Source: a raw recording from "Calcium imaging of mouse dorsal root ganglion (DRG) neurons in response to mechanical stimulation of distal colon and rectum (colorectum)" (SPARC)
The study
Mouse colorectum, spinal nerves and T12 to S1 DRGs were removed together and kept in 32–34°C Krebs solution. The colorectum was stimulated by distension, by fluid flow along its lining and by chemicals, to characterise its sensory neurons and map where they lie in the ganglia.

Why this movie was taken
It is one of many recordings, across mice, ganglia and stimuli, and was not chosen for what it shows. It films the S1 DRG of a male, 26.4 weeks old, zymosan group. VGLUT2 sensory neurons express GCaMP6f (brighter when calcium rises); widefield. Only a small share of a ganglion's neurons serve the colon. The stimulus, read from the file name, is probably graded distension (15 to 60 mmHg); onset times are not recorded. Top: fluorescence, reduced in size. Bottom: same field, aligned, showing each spot's rise over baseline relative to its surroundings (black none, white 4%), lightly smoothed; it hides field-wide changes, and movement, focus shifts or debris can light it up. Rings or crescents there are probably dust. 175 frames, one in 12 kept, over about 35 s (timed from this mouse's other recordings); brief events can be missed. Scale not recorded.

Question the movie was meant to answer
Do any neurons in this ganglion change their calcium signal during the recording and, if so, which and when?

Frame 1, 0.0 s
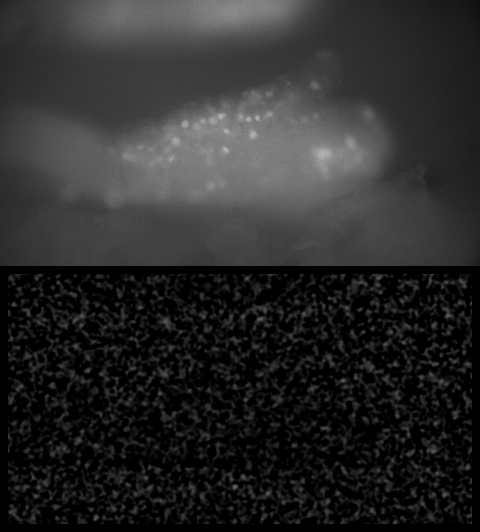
This S1 dorsal root ganglion holds the cell bodies of sensory neurons whose axons run out to the pelvic organs, skin and muscle, and centrally toward the spinal cord. A few of them should reach the colorectum, mostly through the pelvic nerve. When the gut wall stretches, mechanically gated channels in those endings depolarise them; spikes travel up the nerve and can invade the soma, where voltage-gated calcium channels open and GCaMP6f brightens within a fraction of a second, then fades more slowly as calcium is cleared. The probable distension steps would ask which somata are stretch-sensitive, and at what pressure, in a mouse from the zymosan group, an agent used elsewhere to sensitise colonic afferents.

At present the ganglion appears quiet. Dozens of round somata, packed along one margin with a blurred bright group toward one end, stand out from the paler ganglion, which tapers into what is probably nerve or root. Their steady brightness reflects reporter level, resting calcium and depth of focus, so a bright cell is not necessarily a firing one. The rise-over-baseline map shows only fine noise, with no soma-sized spot, so no neuron is detectably above its baseline yet.

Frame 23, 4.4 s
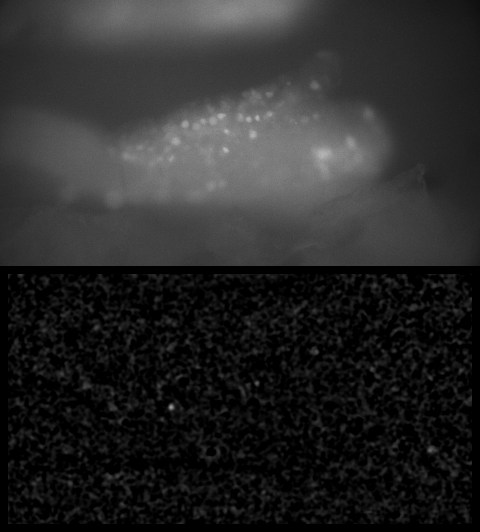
One neuron begins a calcium transient. A compact signal appears at 3.8 s in the cell-rich margin and is still there at 4.4 s; it was absent at 3.6 s. It lies on a small soma pressed against the flank of a moderately bright one, toward the nerve-like end. Its raw fluorescence rises about 2 to 3% while the touching bright soma and the surrounding tissue stay level, so movement explains it poorly. An onset within one sampled interval fits spikes invading the cell body and opening its calcium channels, and the plateau that follows would need a few more spikes or slow clearance.

An earlier, more diffuse rise of about 2% at the ganglion's edge peaks near 1.6 s and has largely faded by 2.2 s. It could be an out-of-focus neuron firing briefly, but its irregular shape also fits debris. Fainter flickers on a few bright somata are near noise and may reflect slight movement; another spot lies off the ganglion, so it is unlikely to be neuronal.

The other neurons stay at baseline, with no group response to suggest a distension step.

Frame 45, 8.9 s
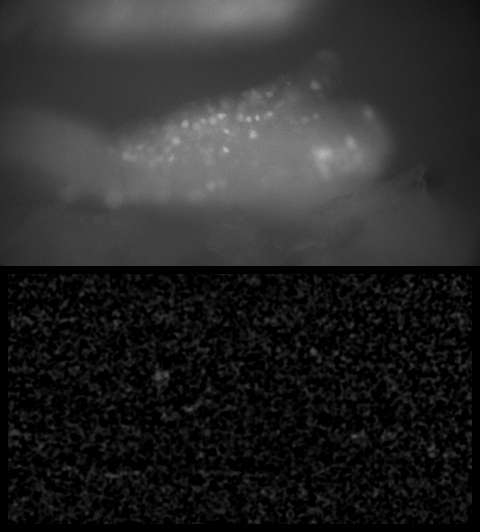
One neuron in the cell-rich margin fires in two bouts and then falls quiet. The small soma that began to brighten earlier climbs to about 7% above baseline in the raw fluorescence at 5.0 to 5.2 s, sinks to 1 or 2% by 6.2 s, returns to about 6% at 6.6 s and is back near baseline by about 8 s. Each rise is quick and each fall takes roughly half a second to halve, as GCaMP6f should behave when brief spike trains let calcium in and pumps and buffers then lower it. Sparse sampling could hide further peaks.

Movement is a poor rival. The touching bright soma does not change, and the rise has no matching dark flank. The ganglion does jerk slightly at 6.6 to 7.0 s, when a row of bright somata flickers faintly, so a small shift may add to the second peak, but the first bout came while the tissue was still.

Near 8.4 s a diffuse patch returns at the same place on the ganglion's edge as the one near 1.6 s, so a blurred neuron or a fixed structure fits better than drifting debris. No group of neurons joins the bouts, and the first began before any visible tug on the preparation, so ongoing activity is likelier than a response to distension. The same soma also fired a similar double bout in another recording, made during fluid flow.

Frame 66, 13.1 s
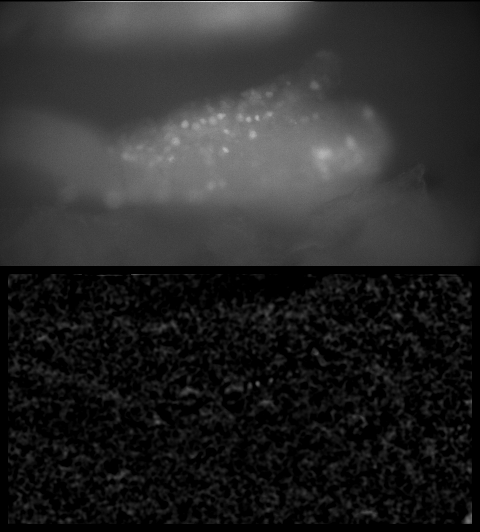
No neuron clearly fires in this interval; the ganglion itself is shifting slightly. From 11.7 s it sits a small fraction of a soma's width from its starting position, and by 13.1 s faint crescents appear across the cell-rich part of the field. They are wider than a soma and share one orientation, which fits dust fixed in the optics while the tissue moves under it. A pair of neighbouring bright somata in the cell-rich row lights weakly at 10.3 s, disappears at 10.9 s and returns unevenly from 11.7 s. Brief firing in both cells could do this, but the first flicker coincides with a small wobble of the whole ganglion, and small, bright, closely spaced somata are where a shift leaves the largest residue.

The neuron that fired earlier shows no new bout. The diffuse patch at the ganglion's edge has faded by 9.9 s without becoming a defined soma. Distension could tug on the attached nerve and cause such motion, but slow drift would do the same at this size, and no stretch-evoked response is evident.

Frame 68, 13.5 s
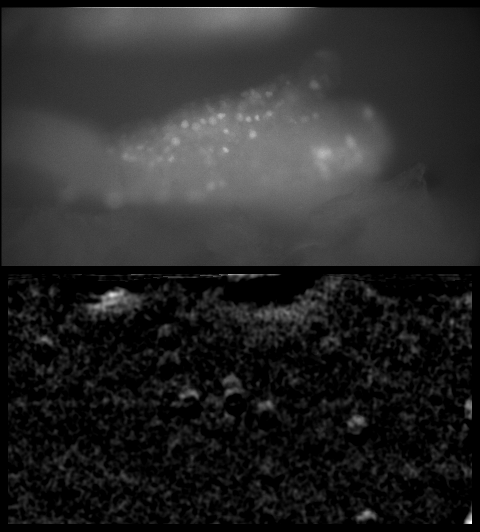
The ganglion is being moved bodily, probably by a distension step, and no neuron clearly fires. Between 13.1 and 13.5 s it is displaced by most of a soma's width, while the somata keep their arrangement and brightness. This jolt is far faster than the earlier drift, so something pulled on the preparation. Another distension recording of this same ganglion and one of the L5 ganglion jolt within half a second of the same time, while a fluid-flow recording of this ganglion does not. Such timing points to the programmed stimulus rather than a bump or a spontaneous contraction; the swelling colorectum could pull through the nerve, or the pressure line could shift the tissue.

The crescents strengthen together and are paired with dark rings wider than a soma, which fits dust fixed in the optics.

The small neighbouring somata lose their faint signal as the shift grows, which weakens the case that they were firing. A mottled patch strengthens within the blurred bright group; an out-of-focus neuron could be responding, but similar patches grow off the ganglion in step, favouring movement. A genuine stretch response should show a time course that differs from the motion.

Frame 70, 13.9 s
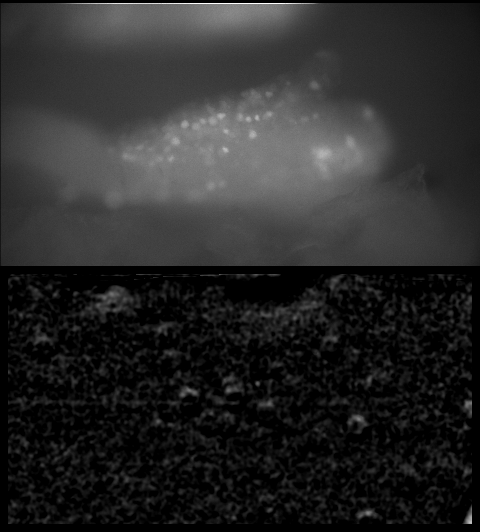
The ganglion is sliding part of the way back toward its earlier position, and no neuron clearly fires as it does so. The displacement shrinks by more than half within about 0.4 s, while the somata keep their arrangement and brightness. The tissue is probably recoiling elastically after a sharp pull, yet it does not return fully, as it would if a distension step first jerks the nerve and then holds it under a smaller load.

The crescents and the patches off the ganglion fade in step with the return, which supports dust and movement as their source. The patch in the blurred bright group persists but now looks ring-like, weakening the case for a responding neuron there.

A tiny spot appears on one small bright soma in the cell-rich row. It could be the onset of a weak calcium rise, but it is faint, narrower than the soma and coincides with motion, so it needs to grow or persist to count. The isolated, blurred soma at the far rim of the ganglion also rises by about 2% with the jolt, too closely tied to the motion to be credited as firing.

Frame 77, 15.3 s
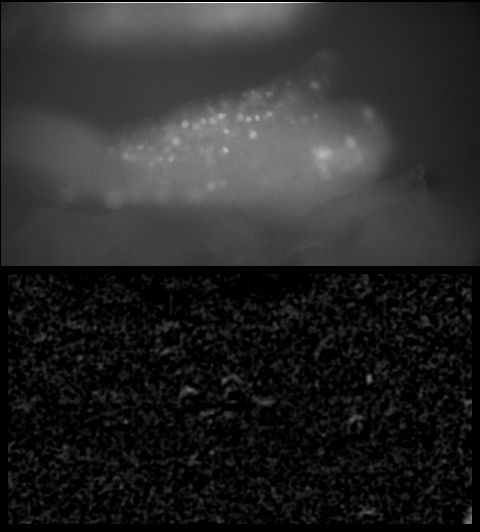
The ganglion is still settling but stays slightly displaced, and no neuron shows a convincing calcium response. The patches off the ganglion, the dust crescents and the ring in the blurred bright group all fade gradually by 15.3 s, while a small sideways offset persists. That slow tail after a fast recoil suggests tissue creeping under a maintained pull, as a held distension step would produce, and it further weakens the idea of a responding neuron in the bright group.

The tiny spot on the small bright soma in the cell-rich row is gone by about 14.5 s, so it fails the test of growing or persisting. A separate bright soma lights weakly near 14.5 s and is almost gone by 15.3 s; a small calcium rise is possible, but residual movement is as likely.

The rim soma is the best new candidate. Its spot stands out more clearly at 15.1 and 15.3 s as the motion signals shrink, about 2 to 3% above its surroundings in the raw fluorescence. Sustained firing of a stretch-sensitive afferent could do this. However, the rise began with the jolt, and in a recording of this ganglion focused at another depth the same soma dims slightly instead of brightening, so a change of focus is likelier.

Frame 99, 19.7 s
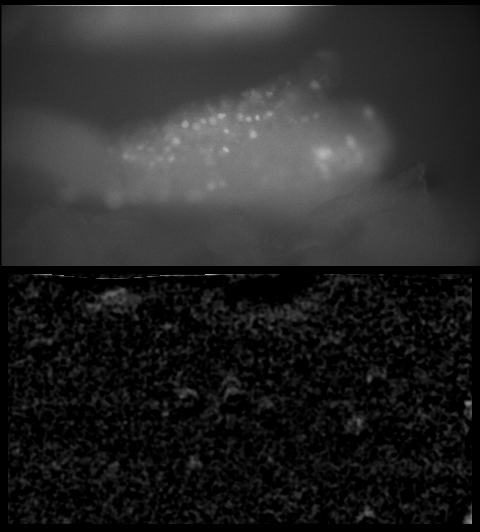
No neuron shows a secure calcium response, and by 19.7 s the ganglion is being displaced again. The rim soma's spot lasts until about 17.9 s, weakens at about 18.1 s and remains only faintly raised. Pinpoint rises on two well-separated somata, one at the nerve-like end and one near the opposite margin, share almost the same time course. The sideways offset left by the first jolt also changes at 18.1 s, nearly 5 s after it began. Mouse colorectal recordings of this kind have used 5 s distension steps (PMC6513768), so the rises probably span one step, but because they begin and end with the displacement a change of position or focus explains them more simply than three neurons firing together.

Another bright soma lights sharply at about 18.1 to 18.3 s and is weak again by 18.9 s. It could be a very brief transient, but it coincides with the release, so a shift residue is likelier.

At 19.7 s the ganglion jumps by more than half a soma's width and diffuse patches return off the ganglion and around the rim soma. This second displacement, about 6 s after the first, again matches the timing in other distension recordings of this mouse and is absent during fluid flow, so it probably marks the next step. No group of neurons responds independently of it.

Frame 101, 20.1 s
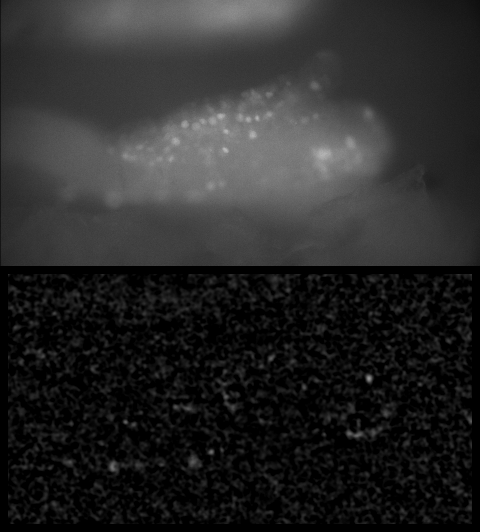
The ganglion recoils from its second jolt and swings slightly past its resting position, and no neuron convincingly fires as it does so. Within about 0.4 s the large displacement disappears, the diffuse patches off the ganglion fade and the dust crescents turn their bright side the other way, while the somata keep their arrangement. A sharp pull followed by a small opposite offset fits a distension step that first jerks the nerve and then holds it.

As the tissue moves, the rim soma regains its compact spot, together with the soma at the nerve-like end and one near the opposite margin, each about 3% above its surroundings in the raw fluorescence. These places lit together after the first jolt too. Afferents driven by the same stretch could fire in step, but at another focal depth these same somata dim in the matching interval, which calcium entry would not do; a focus change explains the repeat.

Two blurred somata along the opposite margin are also raised, one already faintly so during the displacement. Out-of-focus neurons could be responding, but an arc around the blurred bright group strengthens alongside them, favouring motion.

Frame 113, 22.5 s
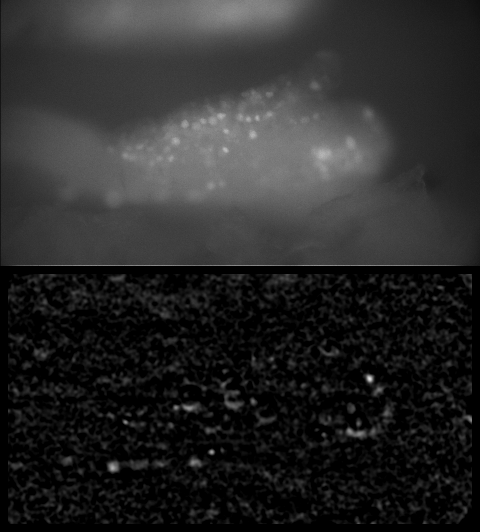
The ganglion is being held in a new position and creeps slightly further, and no neuron can be credited with firing. The rim soma's spot, the blurred somata along the opposite margin and the pinpoint rise near them strengthen gradually from 20.1 to 22.5 s, reaching about 2.5 to 4% above their surroundings in the raw fluorescence. Stretch-sensitive afferents sharing a sustained stimulus could ramp up together. However, the dust crescents and the arc around the blurred bright group strengthen alongside them, and small bright somata in the cell-rich row dim by about 2% at the same time.

Tissue that rolls or sinks under a maintained pull would do both: bring deeper somata toward focus and take the cell-rich row out of it. The rim soma supports this reading, because in a recording of the same ganglion focused at another depth it dims during the matching interval. A held distension step is the likeliest source of the pull, since the same hold appears in other distension recordings of this mouse and not during fluid flow. The map's rises therefore probably report the mechanics of distension, not the firing of its afferents.

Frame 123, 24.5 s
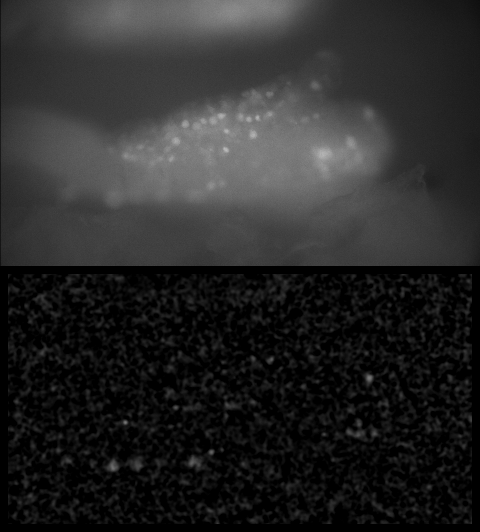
The ganglion is released abruptly between 24.3 and 24.5 s, and no neuron's signal clearly separates from that motion. The dust crescents nearly vanish with the return. The displaced position had been held for about 4.5 s, close to the 5 s distension steps used in this kind of preparation (PMC6513768), so a step probably ended here.

The rim soma, the raised opposite-margin somata and the pinpoint rises lose strength at the same moment, and the dimmed somata of the cell-rich row partly recover. Rises and dips relaxing together fit a return toward the earlier focus better than calcium clearance. Weakened remnants stay in place, as an incomplete return would leave them.

One blurred neuron beside the brightest opposite-margin soma becomes more distinct at 23.9 s and remains at 24.5 s almost as strong as its neighbour. Spikes admitting calcium could outlast the motion this way, but its raw fluorescence hardly changes between 22.5 and 24.5 s, so it emerges mainly because its neighbours shift and fade around it. It is a weak candidate.

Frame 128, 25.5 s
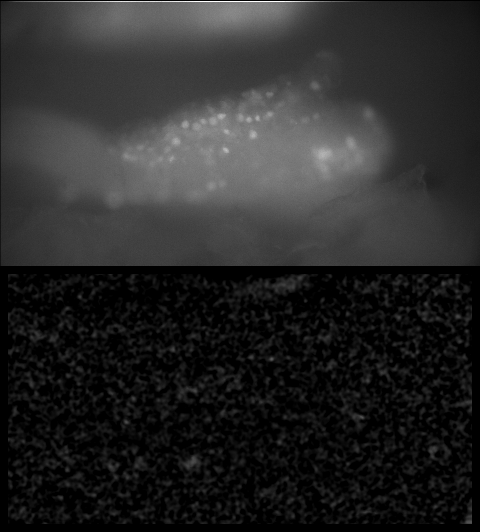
Most neurons fall back toward baseline as the ganglion settles, but one blurred soma on the margin opposite the cell-rich row keeps a weak signal. The rim soma, the brightest opposite-margin soma and the pinpoint rises fade nearly together between 24.5 and 24.9 s, as an ending displacement would make them. The candidate I picked beside that brightest soma fades in the map with them, so its signal was probably motion too.

The surviving soma, near the two small somata on that margin, stays clear until 25.3 s and is weaker and more diffuse at 25.5 s. Calcium lingering after a spike train could decay this way. However, it sits only about 1.6% above its surroundings, close to its level before the second displacement, and in a recording focused at another depth it dims during the same displacements. A slow change of focus is therefore likelier than firing. A faint arc near the cell-rich row and a patch in the tissue beyond the ganglion show that movement has not ended. If the held displacement was a distension step, no group of neurons outlasts it with a shared calcium response.

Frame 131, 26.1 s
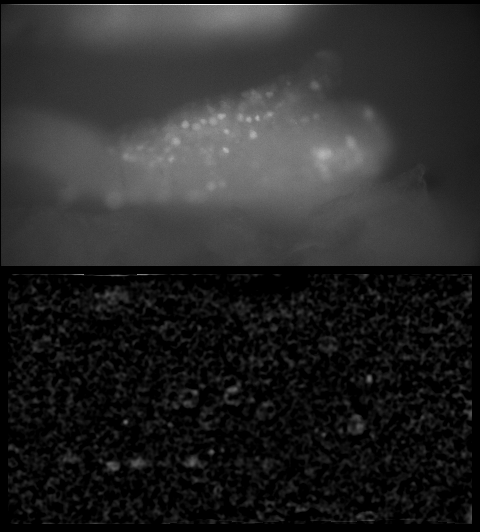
The ganglion is jolted a third time, probably by another distension step, and the neurons that brighten with it are those that brightened before, so motion explains them better than firing. The displacement jumps to about half a soma's width at 26.1 s, as the dust crescents sharpen into rings. The rim soma, the brightest opposite-margin soma and pinpoint rises at the nerve-like end and near the opposite margin are clearest at 26.1 s.

The surviving candidate on the opposite margin stays weakly raised instead of continuing to fade, so a decaying calcium transient is not supported there. Its neighbour strengthens slightly earlier in the map, but both somata are blurred and sit within 1 to 2% of their surroundings.

The abrupt displacements near 13.5, 19.7 and 26.1 s are about 6.4 s apart. The same three jolts, each within half a second of these times, occur in another distension recording of this ganglion and in one of L5, and are missing from a fluid-flow recording. A contraction rhythm would not keep such time across recordings, so the pacing probably comes from the programmed pressure steps.

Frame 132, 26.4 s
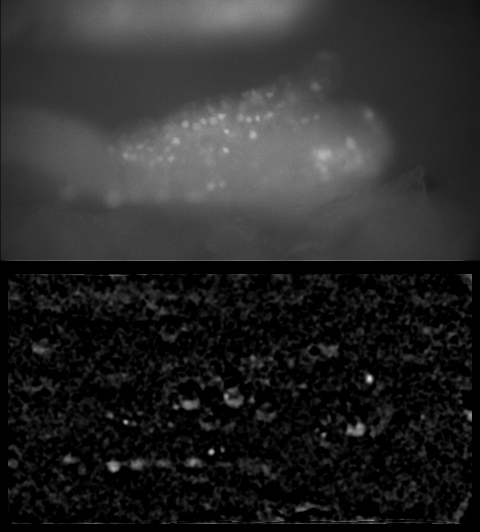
The ganglion swings back and overshoots to the other side of its resting position, and no neuron can be credited with firing. Between 26.1 and 26.4 s the displacement changes sign, and the dust crescents flip their bright side. The second jolt did the same on a smaller scale, so a distension step probably jerks the nerve one way and then loads the ganglion the other way.

The rim soma, a soma at the nerve-like end, the pair of small somata near the opposite margin and the blurred somata along it all strengthen together, to about 2 to 6% above their surroundings in the raw fluorescence. At the same moment small bright somata in the cell-rich row drop by about 5%. Stretch-sensitive afferents could fire in step, but calcium entry would not dim the others, and at another focal depth the rim, nerve-end and paired somata dim instead. A change of focus accompanying the motion is therefore the likelier cause. The rise along the opposite margin also spreads into a broken band, and tissue beyond the ganglion lights too.

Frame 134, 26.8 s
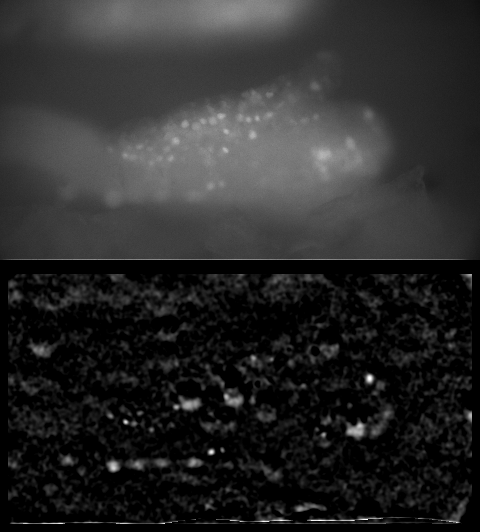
The ganglion stays on the far side of its resting position and creeps slightly further, so the swing at 26.4 s is not simply rebounding. The displacement grows a little by 26.8 s and the dust crescents keep their new orientation, as a maintained pull through the nerve during a held distension step would produce.

The rim soma's spot strengthens and becomes rounder over these 0.4 s. A stretch-sensitive afferent firing through a sustained pull could accumulate calcium this way, and its compact shape looks neuron-like. However, its raw rise over its surroundings barely changes, from about 3.3 to 3.6%, the more numerous small somata at the nerve-like end light as well, and the arc around the blurred bright group returns. Such scattered changes, tied to the displacement, fit a focus change better, and the rim soma's dimming at another focal depth points the same way.

The brightest opposite-margin soma stays raised while its nearest neighbour weakens into a diffuse band, further weakening that neighbour as a candidate. The neuron that fired early in the recording stays silent through this pull.

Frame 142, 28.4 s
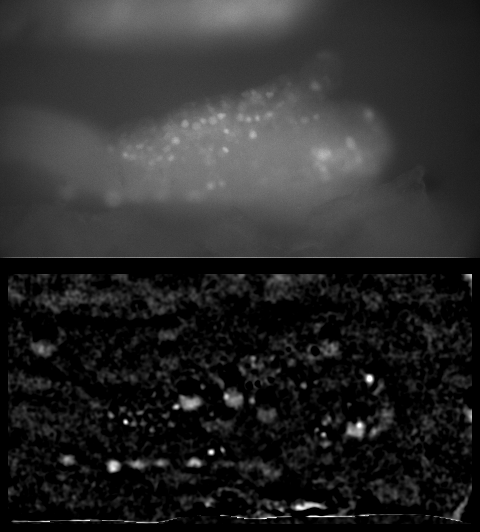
The ganglion holds its displaced position and creeps further, while the neurons settle into a pattern better explained by tilt or refocusing than by firing. The displacement grows slowly to about a full soma's width by 28.4 s. Small somata at the nerve-like end and blurred somata along the opposite margin become slightly sharper in the map, while several somata in the cell-rich row sit about 5% below baseline as small dark pits. Calcium entry would not dim those cells; a ganglion rolling in depth would bring some somata into focus and take others out. A recording of the same ganglion focused at another depth shows the complement: there the nerve-end, paired and rim somata are the ones that dim during this hold.

The rim soma stays strong for 1.6 s, about 4% above its surroundings. Sustained firing of a slowly adapting afferent could hold such a plateau, but the reversal at the other depth argues for the held displacement.

Within the blurred bright group, a compact spot emerges on one soma by about 27.6 s and persists, also about 4% up. Its local appearance makes it a weak candidate, but it grows only as the creep does.

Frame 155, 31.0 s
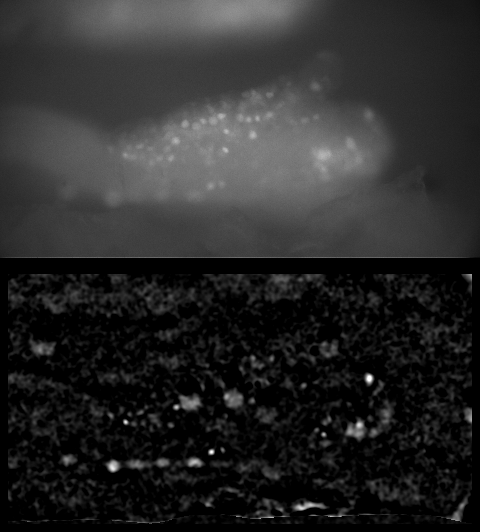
The ganglion holds its displaced position through 31.0 s, and no neuron can be credited with firing. From 28.4 s the displacement stays at about one soma's width, and the same somata stay raised with little change in raw fluorescence: about 7% at the nerve-like end, 6% in the brighter of the paired somata, 4 to 5% in the rim soma, the brightest opposite-margin soma and the spot within the blurred bright group. The dark pits in the cell-rich row stay about 5% below baseline. Any softening of the map at 31.0 s is within its smoothing over time, since neither the position nor these signals has yet eased.

Rises and dips this steady, in cells spread across the ganglion, follow the hold itself. A slowly adapting afferent can fire throughout a stretch and keep its calcium high, so a plateau alone does not exclude firing in the rim soma or the bright-group soma. But the whole set appeared with one displacement and includes cells that dim, which tilt or refocusing produces and spiking does not. The hold has lasted nearly 5 s, as a distension step would.

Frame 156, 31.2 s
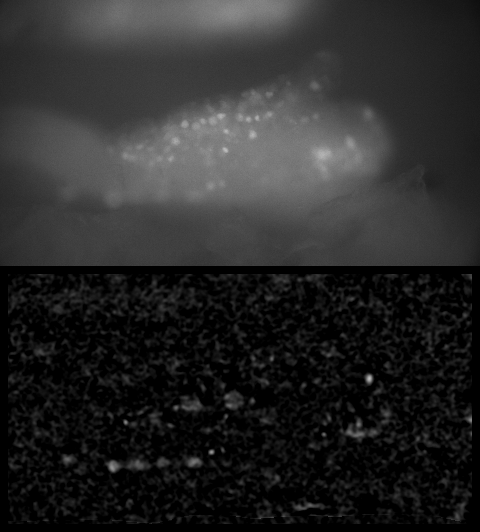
The ganglion is released and springs back to its resting position, and nearly every raised neuron loses signal with it. In about 0.2 s the displacement, steady until 31.0 s, disappears. The dark pits in the cell-rich row largely recover, while the brightest opposite-margin soma, the pinpoint rises at the nerve-like end and near the opposite margin and the spot in the blurred bright group all lose more than half their raw rise. The broad patches that are probably dust fade in step. The neuron that truly fired early in the recording needed about half a second for its signal to halve, so a loss this quick is faster than its calcium clearance, and clearance would not restore the dimmed cells. Mechanical recoil fits better, probably as a distension step of about 5 s ends.

The rim soma dims too, from about 4.5 to 3% above its surroundings, and remains the clearest spot on the ganglion. The remnant could be lingering calcium from firing or incomplete return of this far end of the tissue.

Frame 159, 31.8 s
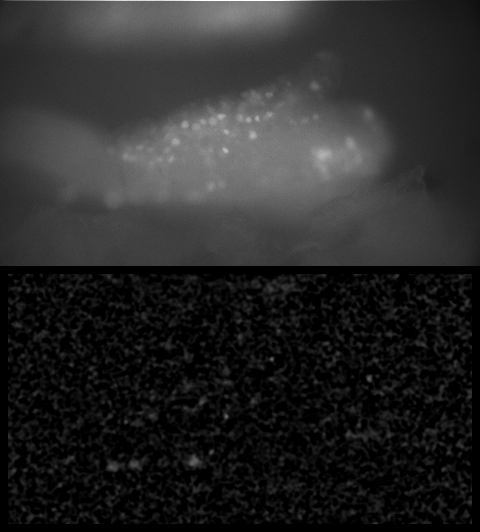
The ganglion is back near its resting position, and the rim soma loses nearly all its signal just after the return. Its spot drops sharply between 31.2 and 31.4 s and is only a faint speck by 31.8 s. Its long plateau was probably displacement and focus rather than a slowly adapting afferent firing: it followed each pull and release, and at another focal depth it dims instead. The end of firing at the end of distension would look similar here, but could not explain that reversal. The paired small somata, the blurred bright group and the dust patches have faded too.

Three blurred somata on the margin opposite the cell-rich row stay weakly raised, by about 1 to 2%, including the one near the paired small somata, which fades least. Calcium being cleared slowly after firing could linger this way. However, they lie along one edge and rose with earlier displacements, so a slight remaining tilt is at least as likely. Tiny specks in the cell-rich row are near noise.

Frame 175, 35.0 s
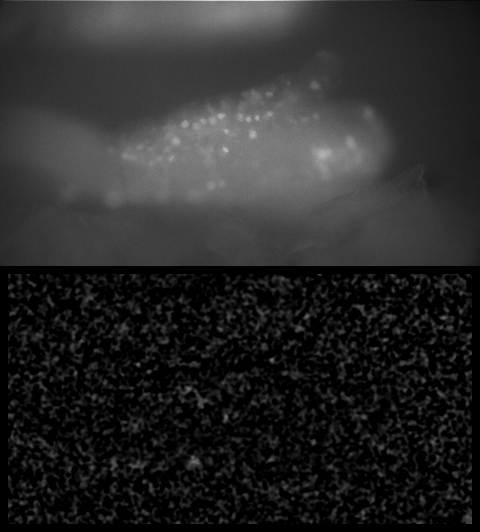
The ganglion ends the recording near rest, and no neuron starts a clear calcium response. Two of the three blurred somata on the margin opposite the cell-rich row fade toward noise in the map, and the rim soma's remnant nearly goes too, as the last tilt relaxing would produce. The third, near the paired small somata, stays about 1.5 to 2% above its surroundings to 35.0 s. Several seconds with little decay is too long for GCaMP6f after one brief spike train, so firing would have to continue or calcium clear slowly. But it already sat at a similar level between the earlier displacements, and it dims rather than brightens at another focal depth, so slow drift in focus is likelier. Faint flickers in the cell-rich row stay near noise.

No new jolt follows the release at 31.2 s, which suits a finished series of distension steps. Those steps produced no calcium response that can be separated from motion. The one clear response remains the cell-rich-margin neuron that fired between about 3.8 and 7 s, before the three large displacements.

